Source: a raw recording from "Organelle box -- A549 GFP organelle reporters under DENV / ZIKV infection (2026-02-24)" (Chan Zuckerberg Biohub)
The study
Live A549 human lung adenocarcinoma cells, each well carrying one GFP-tagged organelle marker, were imaged in 3D every 6 h on a spinning-disk confocal. Conditions were two uninfected wells, dengue virus and Zika virus. Filming began a few hours after virus was added to the infected wells; no dose is given.

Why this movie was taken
It is one of 18 uninfected control fields for this marker (wells A1, B1), here well B1, for comparison with 8 dengue and 9 Zika fields. It was not chosen for what it shows. Left: GFP-tagged MAP4, a marker for microtubules, as a maximum projection that may not span the cells' whole depth. Right: label-free phase of the same field, one plane. Four frames, at 0, 6, 12 and 18 h after the first; 0.352 µm per pixel. Contrast is fixed across the movies; GFP is shown with gamma 0.7 and bright parts can saturate. There is no correction for bleaching, drift or focus. Cells can move, divide or detach unseen between frames. No channel reports infection, and the machine-predicted nucleus and membrane channels are not shown. Fields of one well may overlap and are not independent replicates.

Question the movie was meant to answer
Without virus, how do the MAP4 signal and the cells' number, shape and arrangement compare across 18 h, if they change at all?

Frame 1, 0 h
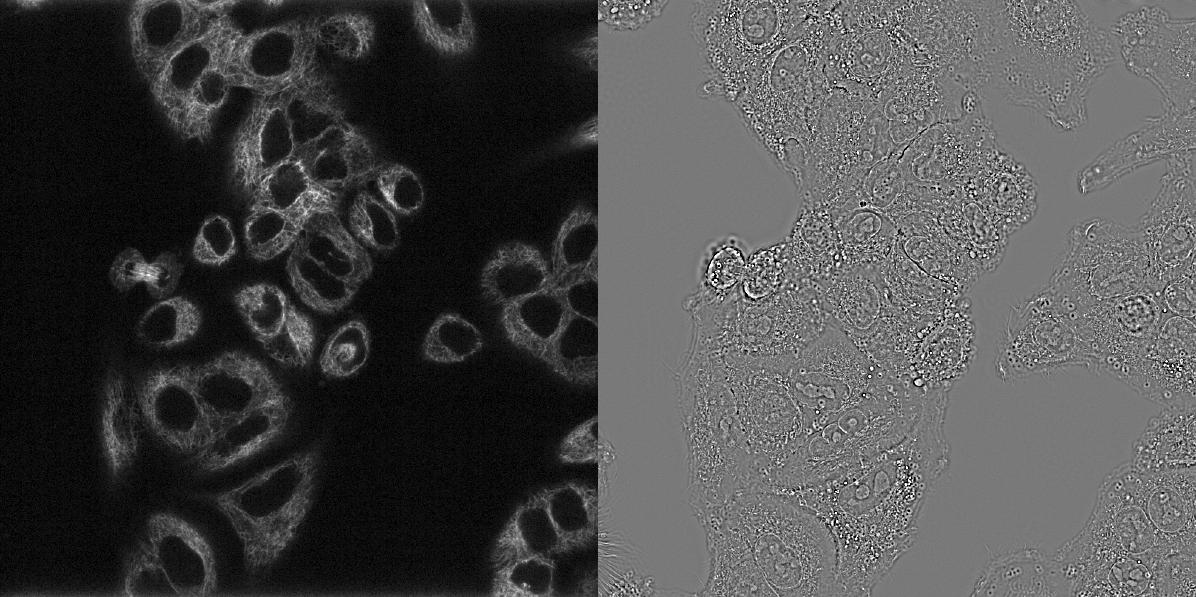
These A549 cells, an epithelial line from a human lung tumour, are growing as cohesive islands and dividing, as an uninfected culture with open space should. MAP4 binds along the microtubule lattice and stabilises it, so GFP-MAP4 shows the network that positions organelles, carries motor-driven cargo and is rebuilt as a spindle at mitosis. Dengue and Zika are known from other work to rearrange the cytoskeleton around their replication sites; this field shows how much the network and the cells change over 18 h without virus.

Most cells are in interphase: MAP4 marks a fine mesh that wraps each nucleus, excludes it, and in several cells is densest on one side, probably near the organizing centre. Some nuclei are indented or folded around a pocket of microtubules, and one cell appears to hold two. At the island's left edge one cell is finishing division, in late anaphase or telophase: two rounded daughters are joined by bright parallel bundles of the central spindle across a narrowing waist.

Phase shows spread cytoplasm joining cells that look separate by MAP4, so the projection probably misses their thin, flat margins, and gaps in MAP4 need not be gaps between cells. Cell-free substrate still separates the islands, leaving room to spread.

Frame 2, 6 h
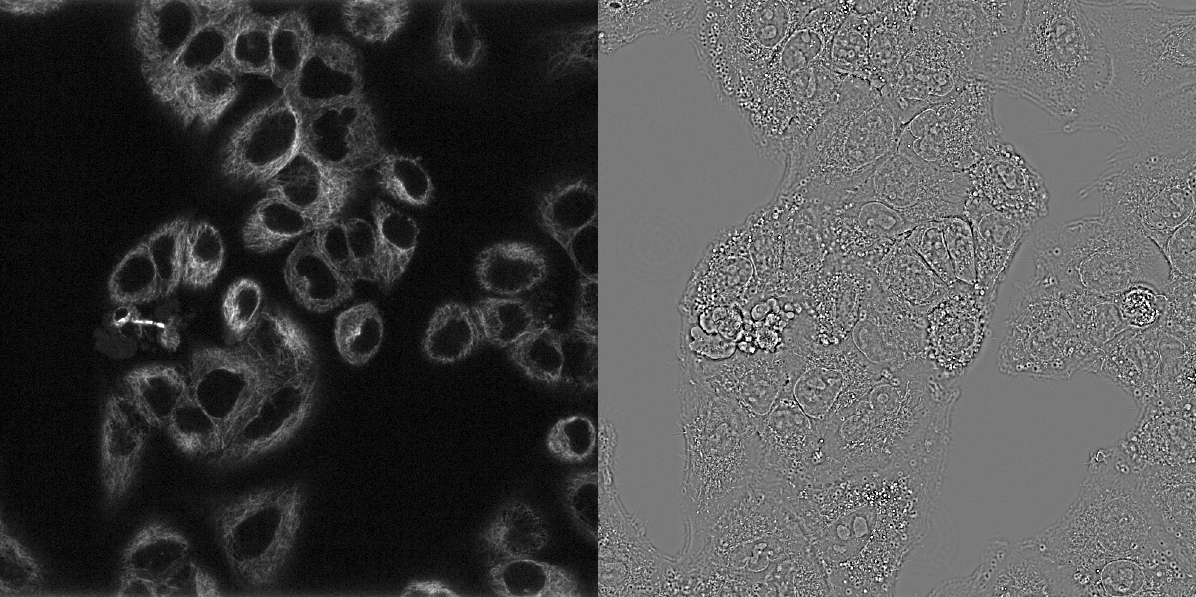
Cell death appears beside ongoing growth, so virus is not needed for a cell to die in this culture. At the island's left edge, about 18 µm from the earlier division, phase shows clustered blebs typical of apoptosis. MAP4 there has collapsed into remnants joined by a very bright, straight rod about 16 µm long that links two blebbing bodies. The dividing pair may have died while joined by its central spindle or bridge; alternatively, it respread as the interphase cells just above and a neighbour died. The rod could also be a bundle reassembled during dying, since apoptotic cells can rebuild a microtubule network (PMC5713361). The 6 h gap leaves this open.

In the right-hand island a refractile, granular sphere about 14 µm wide and almost without MAP4, where a fainter granular body lay at 0 h, is probably a second dead cell.

Elsewhere the interphase mesh keeps its texture and brightness while cells rearrange. In one cell on the central island's margin, the microtubule pocket in its nucleus is now a dense patch to one side with a bright focus, probably near the organizing centre. Two closely apposed small nuclei, separated by a cell border, may be recent daughters. Spreading has cut cell-free substrate from about 28% to 21% of the field.

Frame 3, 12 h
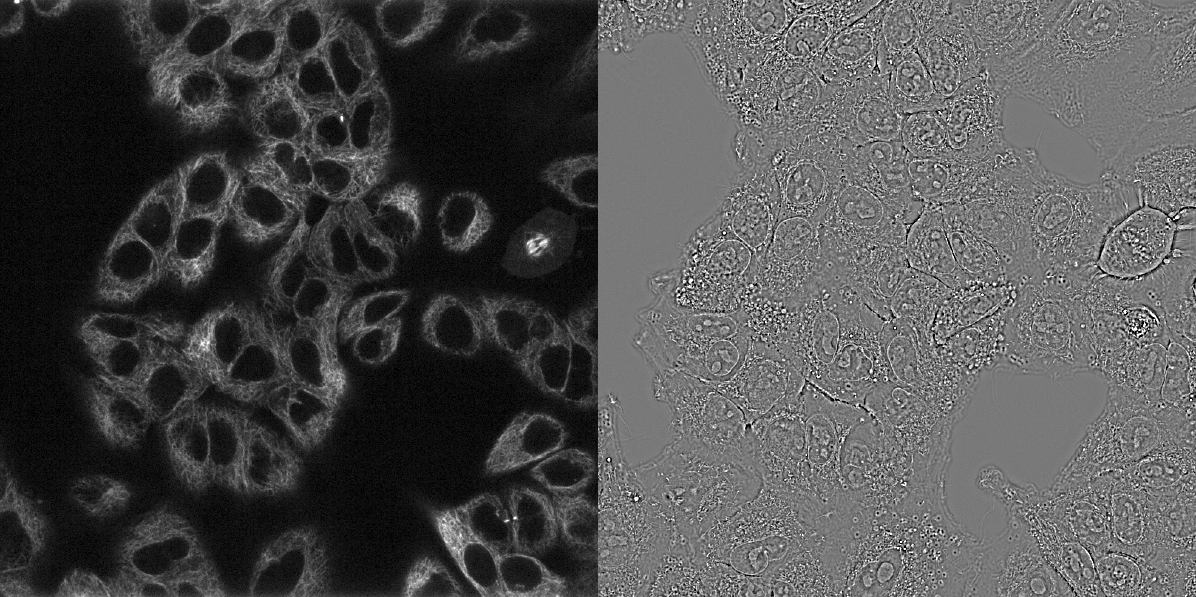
The culture is still proliferating and closing its gaps: by eye about 60 MAP4-ringed nuclei fill the field, against roughly 45-50 at 6 h. At the right, one cell is in mitosis: it has rounded up on retraction fibres, and MAP4 has left the interphase mesh for a compact spindle and a faint, diffuse cytoplasmic pool. Two bright half-spindles flank a darker band, probably chromosomes near metaphase. Paired bright dots about 3 µm apart between two neighbouring cells look like the microtubule bundles flanking a midbody, so these are probably daughters awaiting abscission. A single bright spot in the upper island may be another.

The margin cell with the dense MAP4 patch is replaced by two smaller, apposed cells, probably its daughters, though the division fell between frames.

The large apoptotic blebs and bright rod are gone, but a cluster of small refractile vesicles lies at the death site beside a normal MAP4 mesh. It could be debris taken up by a neighbour or granules of a cell that moved in. In the right-hand island the granular sphere has shrunk to about 11 µm and now sits in a MAP4-lined pocket beside a nucleus, which suggests engulfment by a living cell.

Phase shows cytoplasm now bridging the central and right islands, while the surrounding mesh keeps its texture and brightness.

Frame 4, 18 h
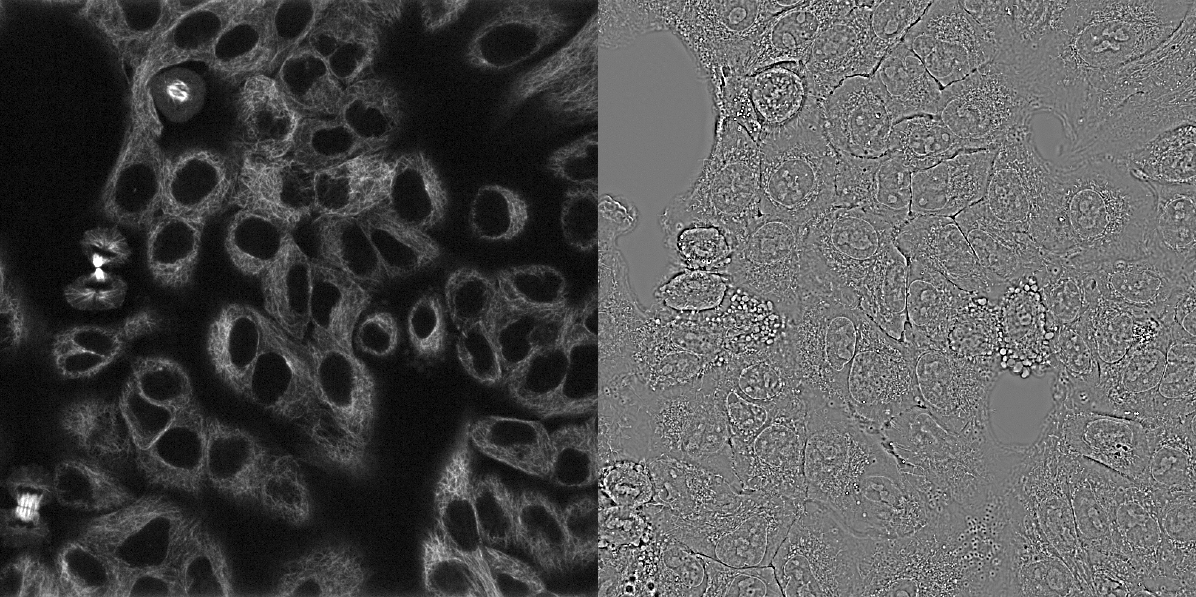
The culture keeps dividing as it nears confluence: three cells or pairs are in mitosis here, so crowding has not yet stopped proliferation. At upper left a rounded cell has traded its MAP4 mesh for a compact spindle over a diffuse pool, probably prometaphase or metaphase. At lower left, broad parallel bundles of a central spindle separate two daughters in late anaphase or early telophase. At the left edge a further pair is later, its bundles pinched into a bright hourglass by the furrow while microtubules regrow around the daughters.

The 12 h mitotic cell is no longer rounded, and the lower-right midbody dots are gone, consistent with completed division and abscission. The apposed small cells have probably separated into two compact neighbours; around one, phase shows many round vesicles or blebs, possibly stress, though its MAP4 ring is intact. Similar, larger vesicles now crowd the 6 h death site, next to the late-dividing pair, and their source is unclear. The granular body in the right-hand island has shrunk further, to about 9 µm, within a MAP4-lined pocket, as expected if a living cell is digesting it.

Spreading cytoplasm has left only about 5% of the field bare, and by eye about 65-70 nuclei are present. Across 18 h, cell number and arrangement change, while interphase MAP4 shows no obvious sustained change in texture or brightness.

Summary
These uninfected A549 cells use a MAP4-decorated microtubule mesh in interphase and rebuild it as a spindle at each division, which here drives growth from separate islands toward confluence. At 0 h most cells carry a mesh around an excluded nucleus, and one pair is in late anaphase or telophase. By 6 h a cell or pair near that site has become apoptotic, its MAP4 reduced to remnants and a bright rod, while neighbours keep normal networks; a second, probably dead body sits in the right-hand island. At 12 h one rounded cell has a compact spindle over a diffuse MAP4 pool, paired dots suggest a late intercellular bridge, and the islands are joining. The right-hand body shrinks from about 14 to 9 µm between 6 and 18 h and comes to lie in a MAP4-lined pocket, probably engulfed. At 18 h three cells or pairs are in mitosis, at stages from prometaphase or metaphase to telophase, and only about 5% of the field is bare. Proliferation and spreading both probably fill the space; the 6 h interval hides most divisions, and cells can also enter from outside the field.

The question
The movie answers this largely for one field. Without virus, the interphase MAP4 mesh shows no sustained change: median brightness within MAP4-positive areas varies by less than 10% without a trend, and fine texture falls only about 5%. MAP4-positive area rises from about 31% to 54% of the field as cells accumulate. Nuclei counted by eye go from about 40 to 45-50, 60 and 65-70, and bare substrate falls from about 28% to 21, 12 and 5%. Two other uninfected fields, one from each well, likewise keep steady MAP4 brightness while bare substrate shrinks. The large changes are local: spindles and central-spindle bundles (0, 12 and 18 h), possible midbody dots (12 h) and cell death (from 6 h). Shape varies with mitotic rounding, spreading and crowding, and was not measured. Counts are approximate, the brightness measure uses a fixed threshold, bleaching is uncorrected and the projection misses thin margins. Infected fields should be compared at matched times and densities, with mitotic and dying cells separated.

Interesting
1. Microtubules fill pockets in some nuclei at 0 h; in one cell at the island's margin the dense patch lies to one side by 6 h. Microtubules near the centrosome may indent the nucleus, or an already lobed nucleus may simply accommodate them. The pocket is clear, its cause uncertain. Lamin, DNA and pericentrin labelling in 3D, with nocodazole washout, would test this.

2. The dying cell or pair at 6 h carries a straight, very bright MAP4 rod about 16 µm long while its mesh has collapsed. Stable bridge microtubules may outlast interphase ones, or microtubules may reassemble during dying, as apoptotic cells can do (PMC5713361). The rod is clear; its origin is not. Imaging every few minutes with a caspase reporter, then staining tubulin and PRC1, would separate these.

3. Uninfected cells probably clear their own dead: the granular body in the right-hand island shrinks inside a MAP4-lined pocket. Epithelial cells are known to engulf apoptotic cells (PMC5712531). Confidence is moderate, because a projection cannot prove the body is inside. Membrane and lysosome dyes in 3D would test it.

4. The granule-rich margin cell and its probable daughters at 12 and 18 h, and the vesicles crowding the 6 h death site at 12 and 18 h, could reflect storage, stress or engulfed debris. Confidence is low, because lineage is inferred. Continuous tracking with lipid-droplet, lysosome and death dyes would separate these.

